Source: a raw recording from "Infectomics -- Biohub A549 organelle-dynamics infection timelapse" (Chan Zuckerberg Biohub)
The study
Live A549 human lung adenocarcinoma cells carrying fluorescent reporters are filmed over time on Mantis, a combined label-free and light-sheet microscope, to follow organelles with and without flavivirus infection. With this marker the archive holds 9 uninfected fields and 45 fields given dengue virus at MOI 5.

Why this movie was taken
It is one field of the uninfected control (no virus or vehicle added), for comparison with the dengue wells. Left panel: fluorescence, green = TOMM20 (mitochondria), magenta = pAL40 (viral infection reporter). From general knowledge, not the record, such sensors are anchored in the endoplasmic reticulum and move into the nucleus once cut by the viral protease. Right panel: label-free phase of the same field, one plane. There are 67 frames, 30 min apart, from 4 h to 37 h after the other wells were infected; 0.227 µm per pixel. Fluorescence is a projection that may not span the whole cell depth, at gamma 0.7 and fixed contrast; the brightest parts can saturate. Bleaching, drift and focus are uncorrected. Fields of one well may overlap. The field was not chosen for any event.

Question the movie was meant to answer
Without virus, how do the cells, their mitochondria and the reporter signal look and behave over this period?

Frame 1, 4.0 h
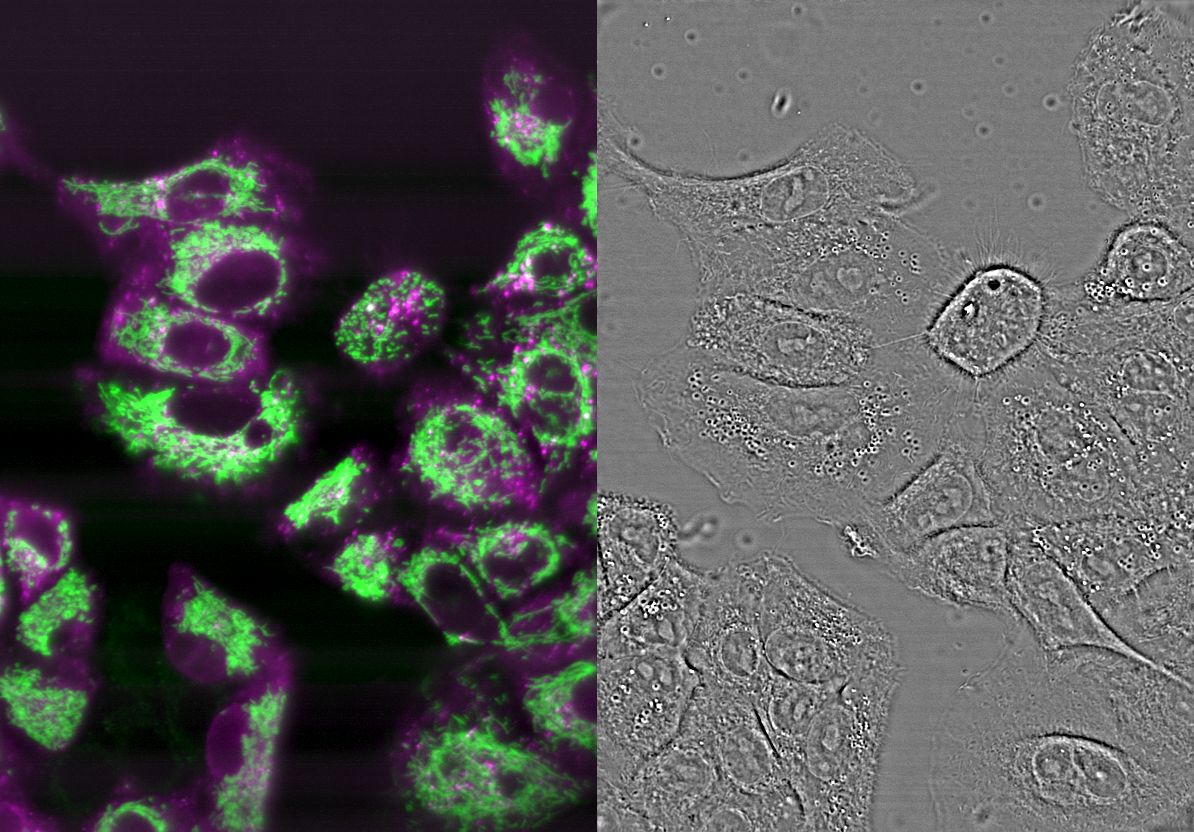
These A549 cells, a lung adenocarcinoma line that grows as adherent epithelial islands, carry TOMM20, an import receptor of the mitochondrial outer membrane, so its signal outlines the organelle that supplies ATP and hosts antiviral MAVS signalling. The second reporter, pAL40, is probably held at the ER until a viral protease cuts it and frees it to enter the nucleus. With no virus here, the field should show how much mitochondrial shape, reporter placement and cell number change through growth, division and imaging alone.

At 4 h the cells look healthy: they are spread flat with distinct nuclei and nucleoli, and open substrate remains between islands for them to grow into. Most hold dense, tubular mitochondria around the nucleus, often heaped on one side, while their thin margins hold few. pAL40 lies mainly in the cytoplasm and in bright puncta, perhaps lysosomes or reporter aggregates; a faint haze over some nuclei may be cytoplasm above or below them in the projection. Refractile granules crowding several cells are probably lipid droplets.

One rounded cell, tethered by fine retraction fibres, has short mitochondria scattered throughout with no nuclear gap. That suggests mitosis, when mitochondria normally fragment, though stress rounding is possible. A large neighbour appears to have two nuclei.

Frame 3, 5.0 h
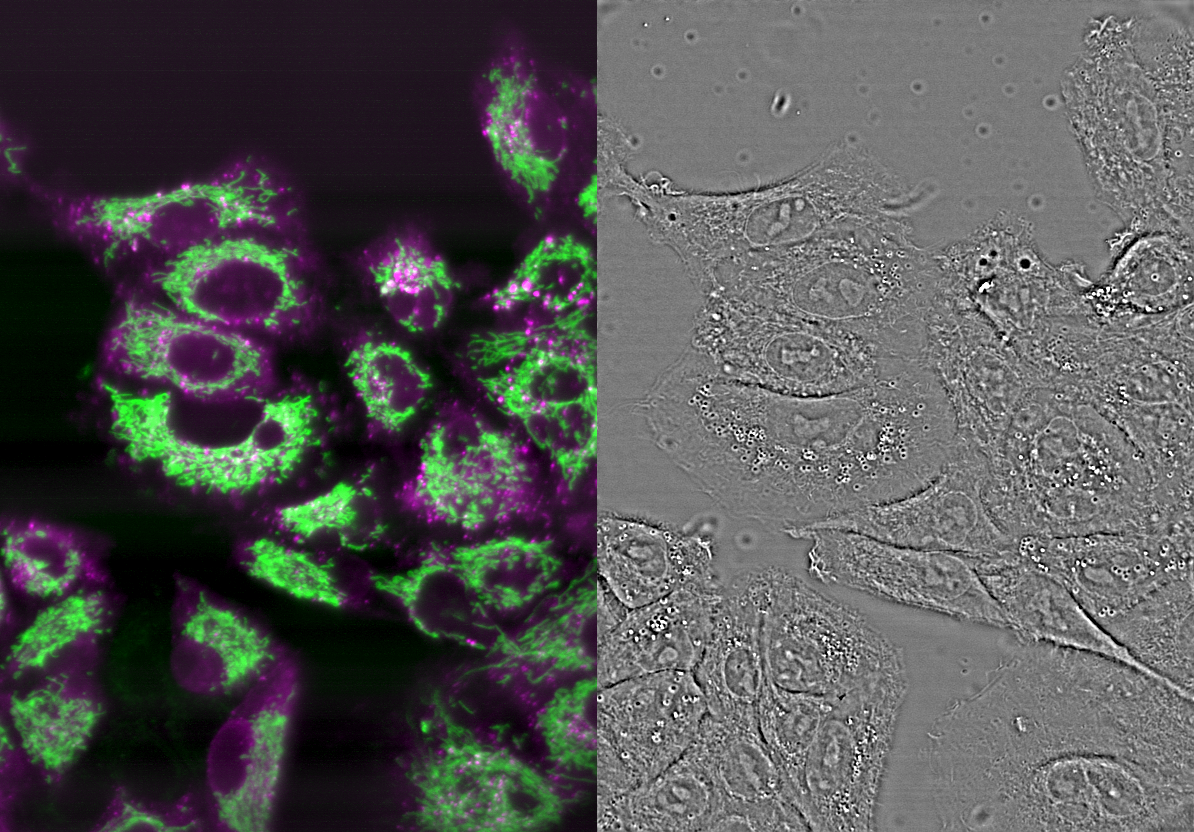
The rounded cell has divided, which settles the earlier doubt in favour of mitosis. By 4.5 h it had become two small, still-rounded daughters with ruffled edges, and by 5 h both have flattened back onto the substrate between their neighbours. Their mitochondria have gathered around each re-formed nucleus but remain short, curled pieces, little longer than in the mother. Organelle position therefore recovers before network length, as if microtubule tracks return first and mitotic fission (driven by Drp1 in other cells) gives way to fusion more slowly.

The daughters did not share everything equally. pAL40 puncta, already clustered on one side of the mother, now crowd beside the nucleus of one daughter, along with a strongly refractile body, while the other has few. This suggests the puncta are discrete bodies, such as lysosomes or aggregates, partitioned by position, so punctate signal can differ between sister cells without virus.

Two cells at the island edge extend into the gap; one has elongated and carried its mitochondria forward, consistent with migration. pAL40 shows no clear new nuclear accumulation.

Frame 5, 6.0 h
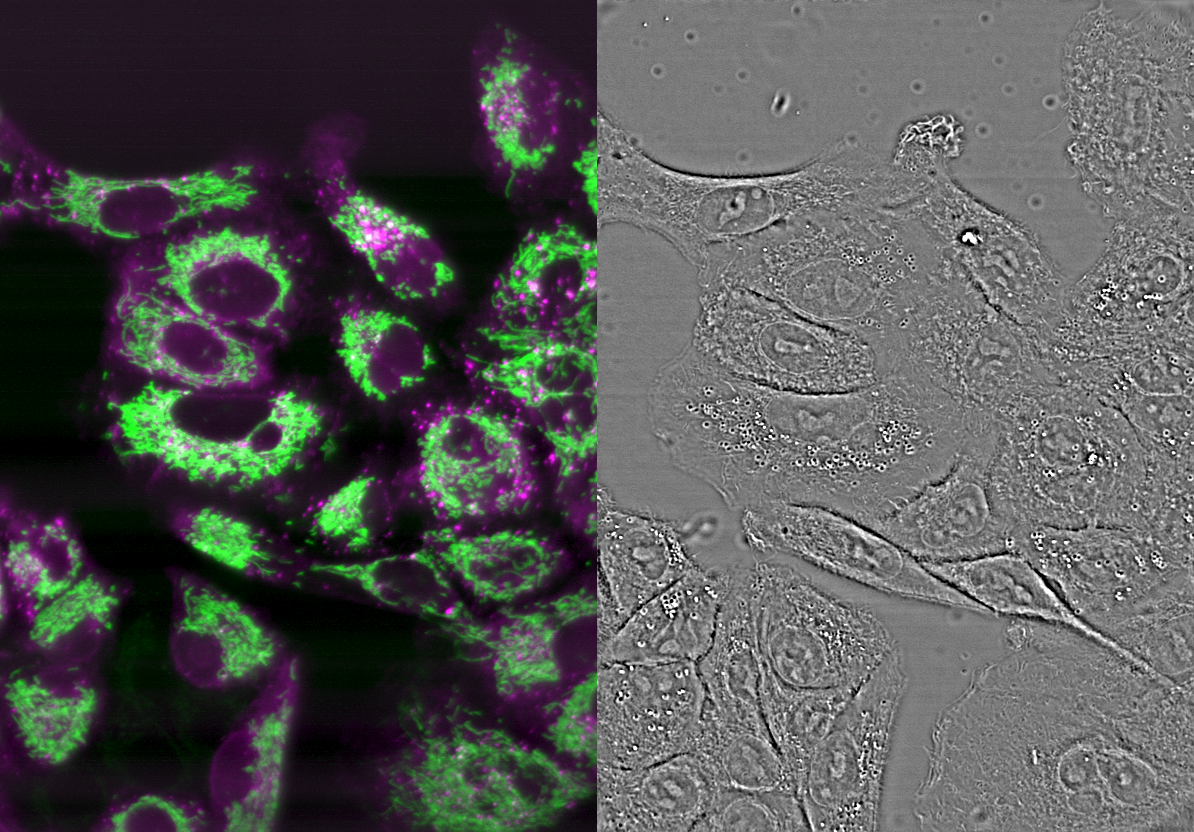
The puncta-rich daughter has polarised and is now pushing into open substrate. At 5 h it was compact; by 6 h it is elongated, with a ruffled protrusion at the free edge that is probably built by branched actin. Most of its mitochondria and pAL40 puncta lie between nucleus and protrusion, which would fit organelles gathering around a centrosome ahead of the nucleus. Its sister, enclosed by neighbours, has stayed put, with mitochondria heaped on one side of its nucleus. Access to free edge may explain the difference. Mitochondria in both daughters still look short and curled beside their neighbours' threads, so network recovery is unfinished at least an hour and a half after cleavage.

The elongated edge cell continues along the gap, its mitochondria ahead of its nucleus, while the cell behind follows in contact.

pAL40 shows no clear new nuclear accumulation, although the faint nuclear haze differs between cells, a baseline to remember when judging infected wells.

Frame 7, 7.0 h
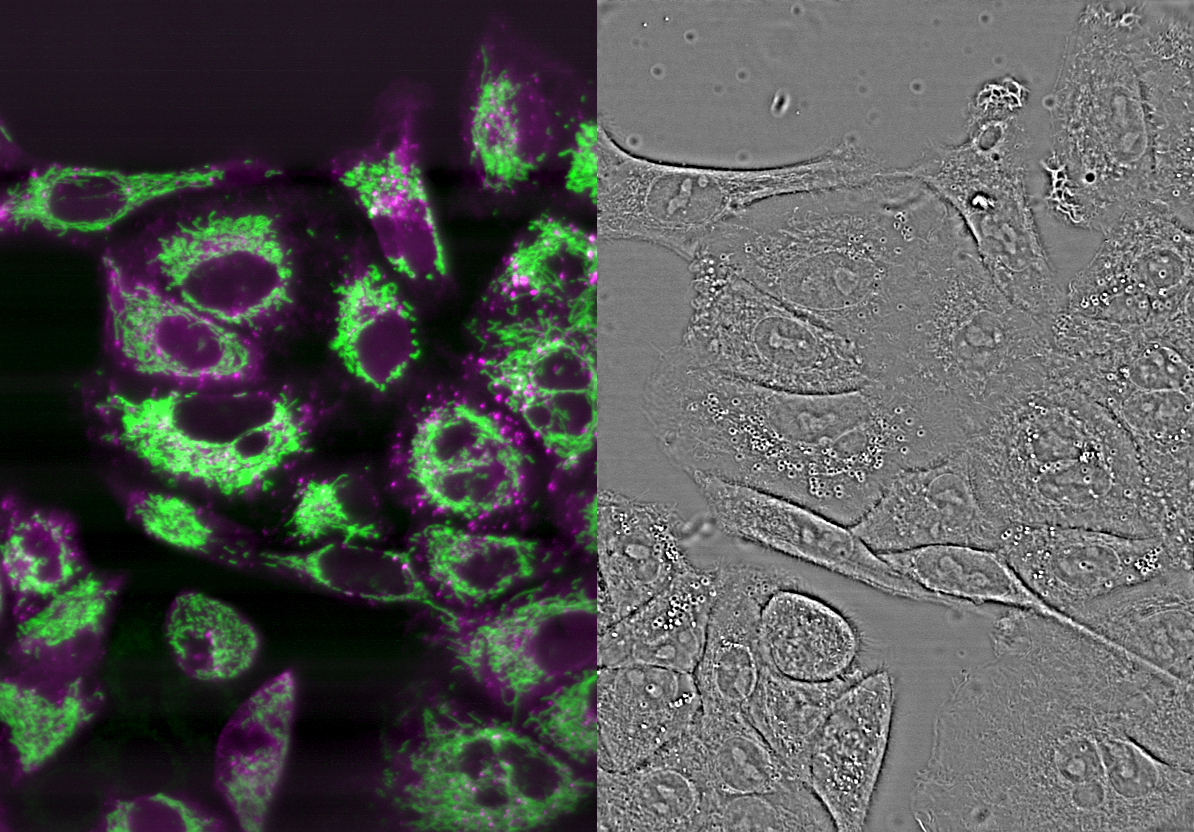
Two neighbouring cells in the lower-left island now appear to be entering mitosis. At 6.5 h both were still flat, with a clear nucleus and mitochondria massed on one side. By 7 h one has rounded up, lost its distinct nuclear outline, and spread short mitochondria through most of its volume. An irregular mitochondria-poor patch remains, perhaps where chromosomes and spindle are assembling. The edge cell beside it has pulled in to a thick spindle shape, and its nuclear gap has filled with scattered mitochondria, so it is probably at a similar or slightly earlier stage, though plain retraction is possible. pAL40 mixes with the mitochondria in both, so a compartment readout would be unreliable in such cells.

The puncta-rich daughter still ruffles at its free edge and has narrowed. Its nucleus carries more pAL40 haze than its neighbours', probably from its greater thickness in projection. The elongated edge cell keeps advancing, mitochondria first.

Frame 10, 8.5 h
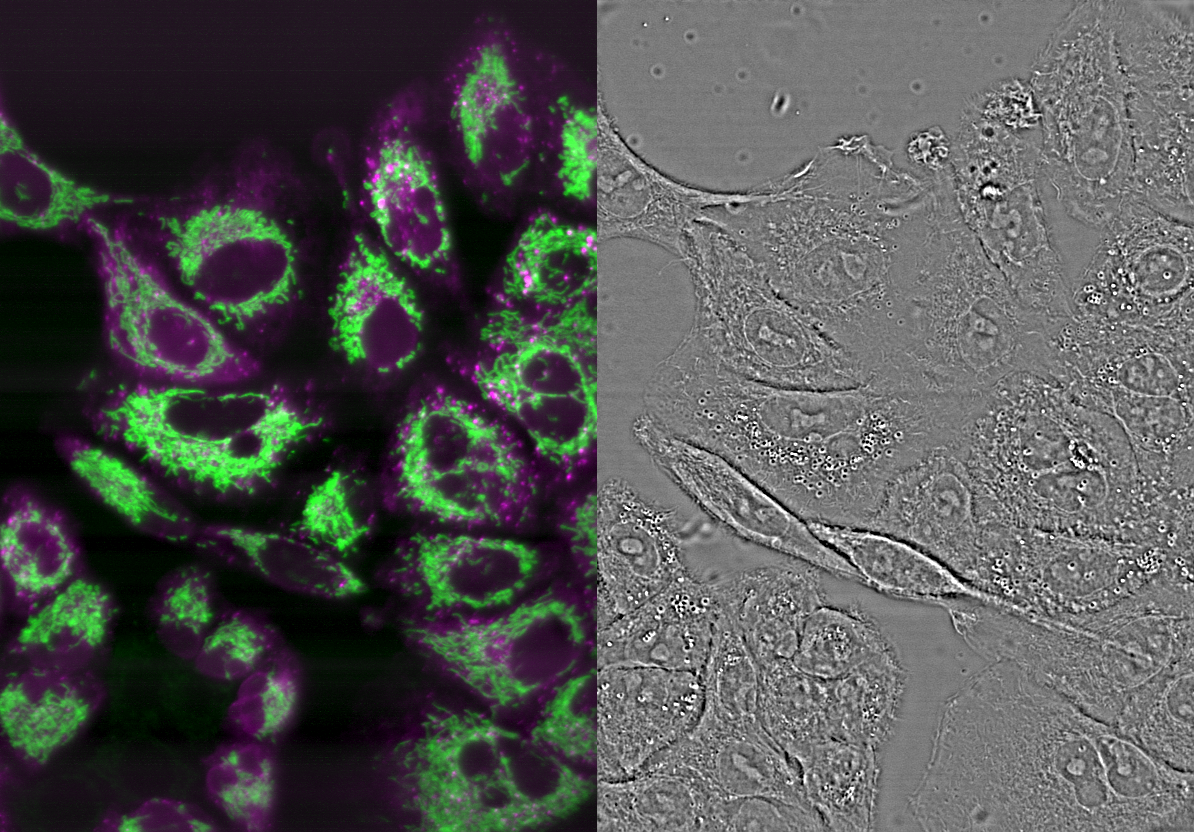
Both suspected mitotic cells have divided, so the spindle-shaped edge cell was in mitosis, not merely retracting. By 7.5 h there were two pairs of compact daughters, several still refractile and rounded. Since both mothers were flat with nuclei at 6.5 h, visible rounding and cleavage took about an hour or less, arguing against mitotic arrest from imaging.

By 8 h the daughters had respread and re-formed nuclei; by 8.5 h their mitochondria had moved from scattered or ring-like arrangements to dense patches beside the nuclei, probably as interphase microtubules returned. pAL40 haze lies over the daughters' nuclei, but at only about 0.4 to 0.8 of the neighbouring cytoplasm, much as over their mothers' nuclei before rounding. Nuclear-envelope breakdown and re-formation therefore did not visibly load these nuclei with reporter.

At the upper island edge, a cell stretches toward the gap, drawing long mitochondria into its extension, while its neighbour shifts away. The elongated lower edge cell still advances mitochondria first, and the puncta-rich daughter has broadened.

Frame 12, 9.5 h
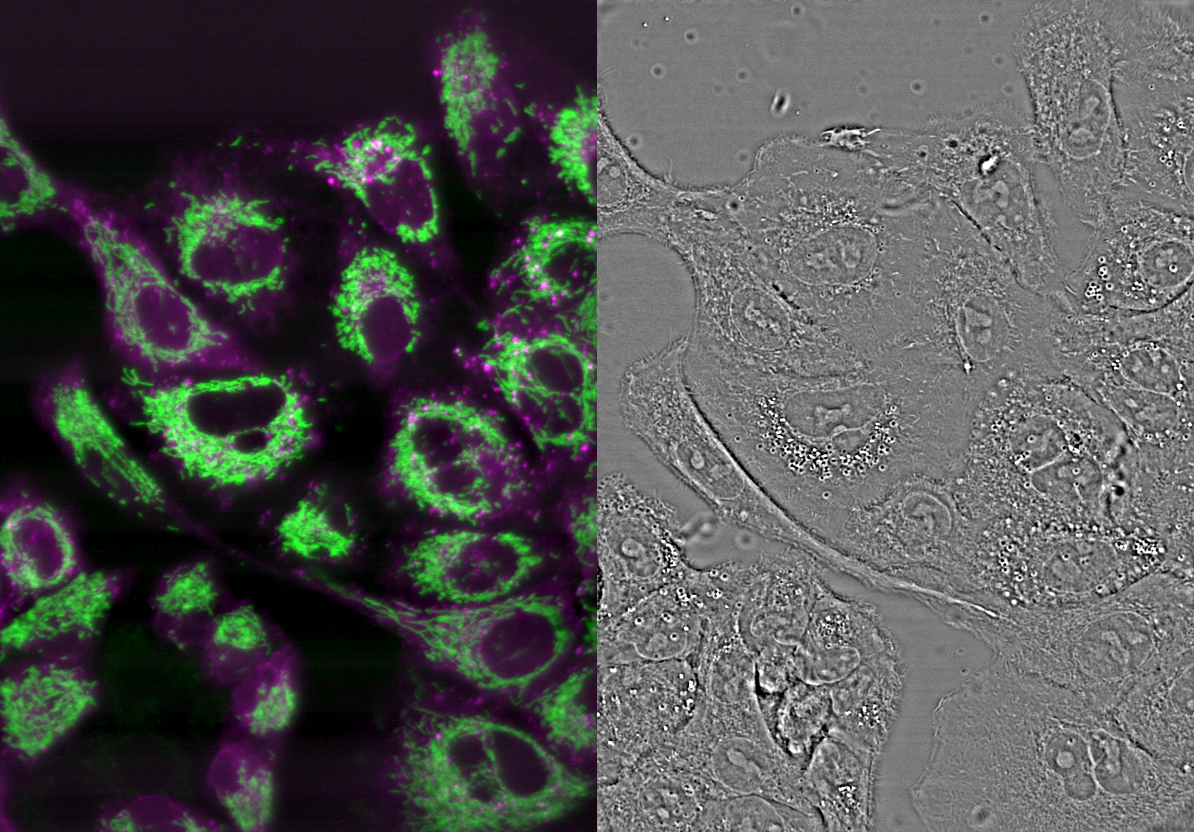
Cells along the free edge are exchanging places as attachments release and new protrusions spread. The cell that followed the elongated lower edge cell left its position between 8.5 and 9 h. At 8.5 h it was drawn into a spindle with a long process lying over its neighbours. A refractile round body lies near the far end of that process at 9 h and is gone by 9.5 h, which would fit recoil and detachment. However, no TOMM20 or pAL40 signal is seen with it, although the missing cell carried both, so it may have floated above the imaged layer or be an unrelated drifting cell. Division or gradual death is not seen. A neighbour has since sent a thin, mitochondria-bearing process into the vacated space.

The leading cell stays, opening a broad front lamella and trailing a long, thin tail. Its mitochondria sit mostly ahead of the nucleus, with parallel threads alongside, probably following microtubules.

At the upper edge, ruffles give way to a smooth lamella that fills part of the gap, as the puncta-rich cell gathers its mitochondria toward it. The recent daughters keep compact mitochondria and ruffle where they meet. pAL40 shows no clear new nuclear accumulation.

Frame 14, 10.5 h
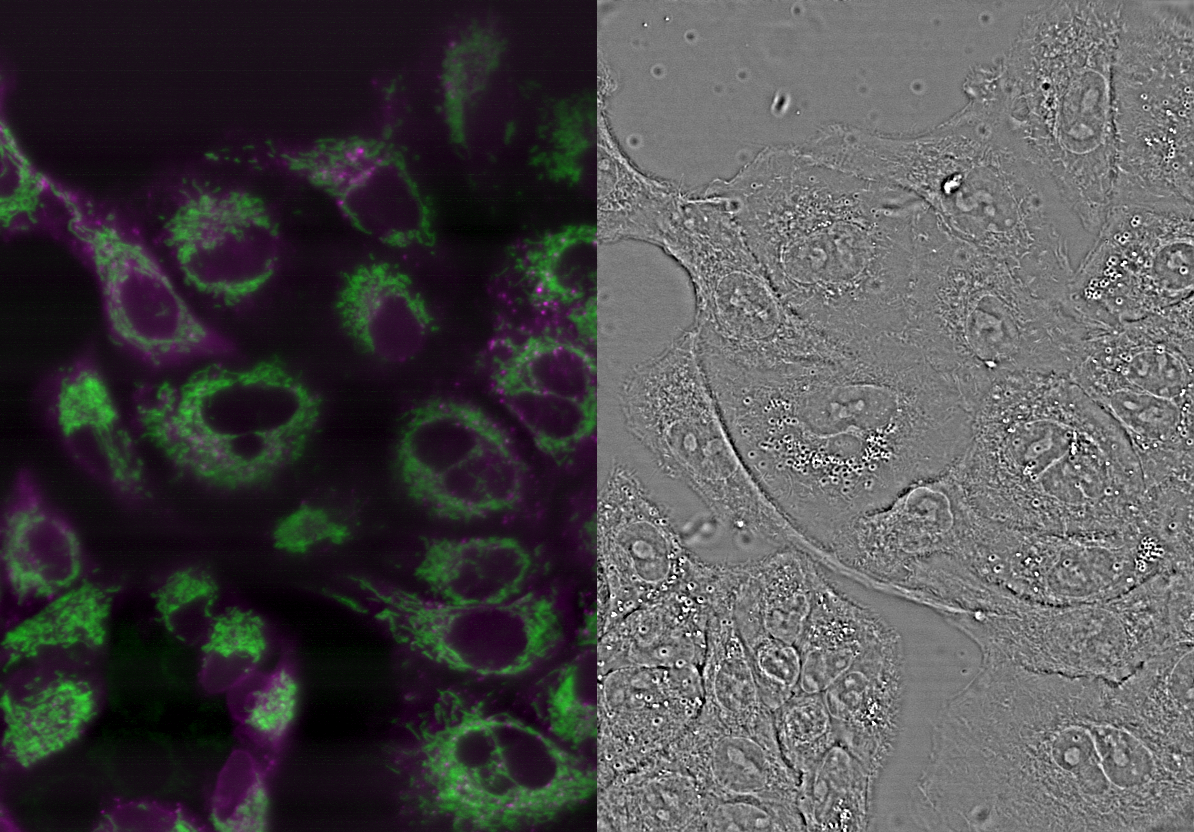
The newest daughter cells are settling back into the lower-left epithelial island. The ruffled, raised contacts between them at 9.5 h subside by 10 h, and by 10.5 h they lie flatter, with clear round nuclei and mitochondria still massed to one side. pAL40 haze persists over some of their nuclei, but it stays dimmer than the cytoplasm beside them, as it was in their mothers before division. It therefore looks like a standing background, perhaps out-of-focus ER above and below the nucleus, rather than reporter that entered during mitosis.

At the upper edge, a cell pulls in and ruffles at 10 h, then stretches out again by 10.5 h and meets its neighbour's advancing lamella, narrowing the gap. The puncta-rich cell strings mitochondria toward this front. Within the main island, a small cell develops a raised, ruffled border, perhaps contracting or crawling against its neighbours.

TOMM20 and pAL40 both dim at 10.5 h, unevenly and while phase looks healthy. Two other fields of this well do not dim then, so local focus or illumination, rather than mitochondrial loss, is the likely cause.

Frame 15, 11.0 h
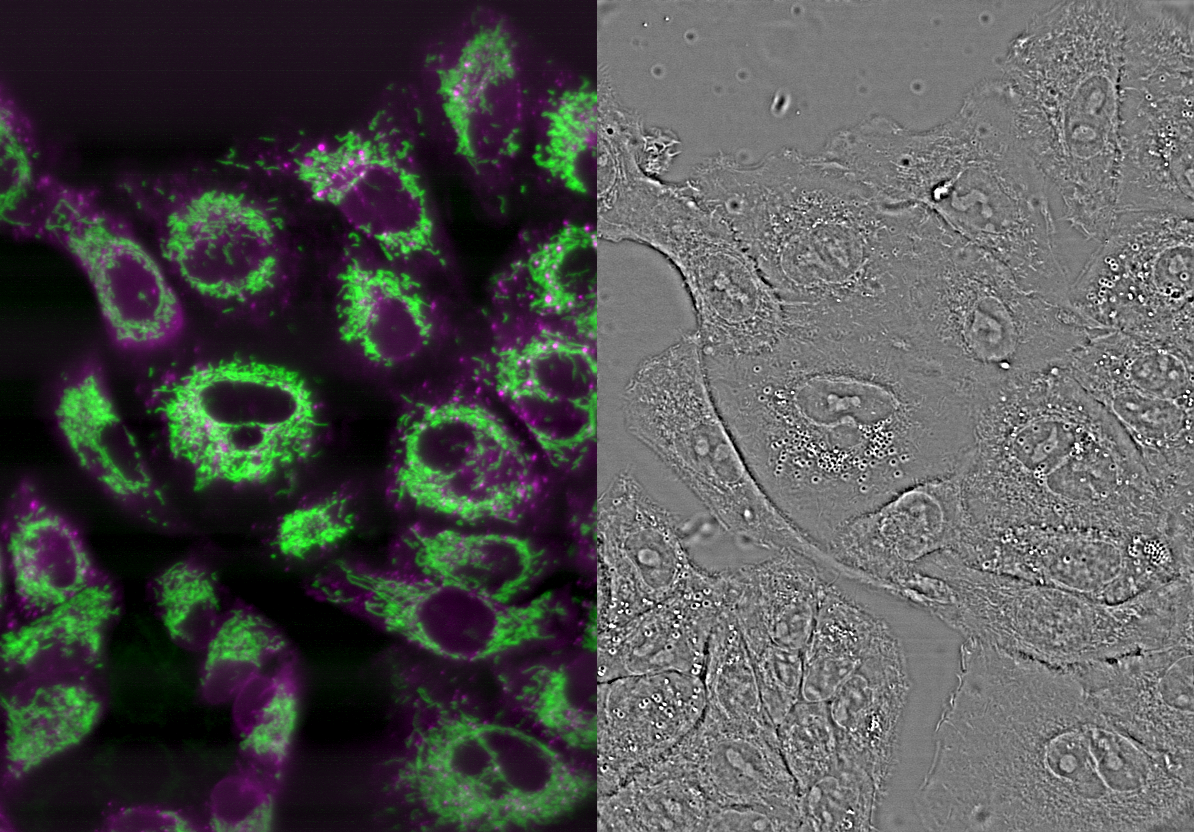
The TOMM20 and pAL40 signals recover within 30 min across cells whose phase appearance has stayed healthy, which supports a focus or illumination dip at 10.5 h rather than mitochondrial loss. With sharper detail, mitochondria resolve as many short rods and curved threads, densest around nuclei and sparser in the thin margins. pAL40 puncta are distinct round bodies among them, most obvious on the leading side of the puncta-rich cell, still fitting lysosomes or aggregates.

The newest daughters in the lower-left island keep flattening, packing against each other as elongated, straight-sided cells. Several nuclei there still carry pAL40 haze below the level of their cytoplasm; without virus, this sets a background for nuclear signal.

At the left end of the upper edge, a different cell margin bunches into a ruffled tuft, so brief protrusion and withdrawal is shared by cells along this front. The small cell within the main island keeps its raised border, so its contraction or crawling lasts beyond a single frame. The lower edge cell's long tail has drawn in by roughly 15 µm since 10.5 h, probably as its rear adhesions release.

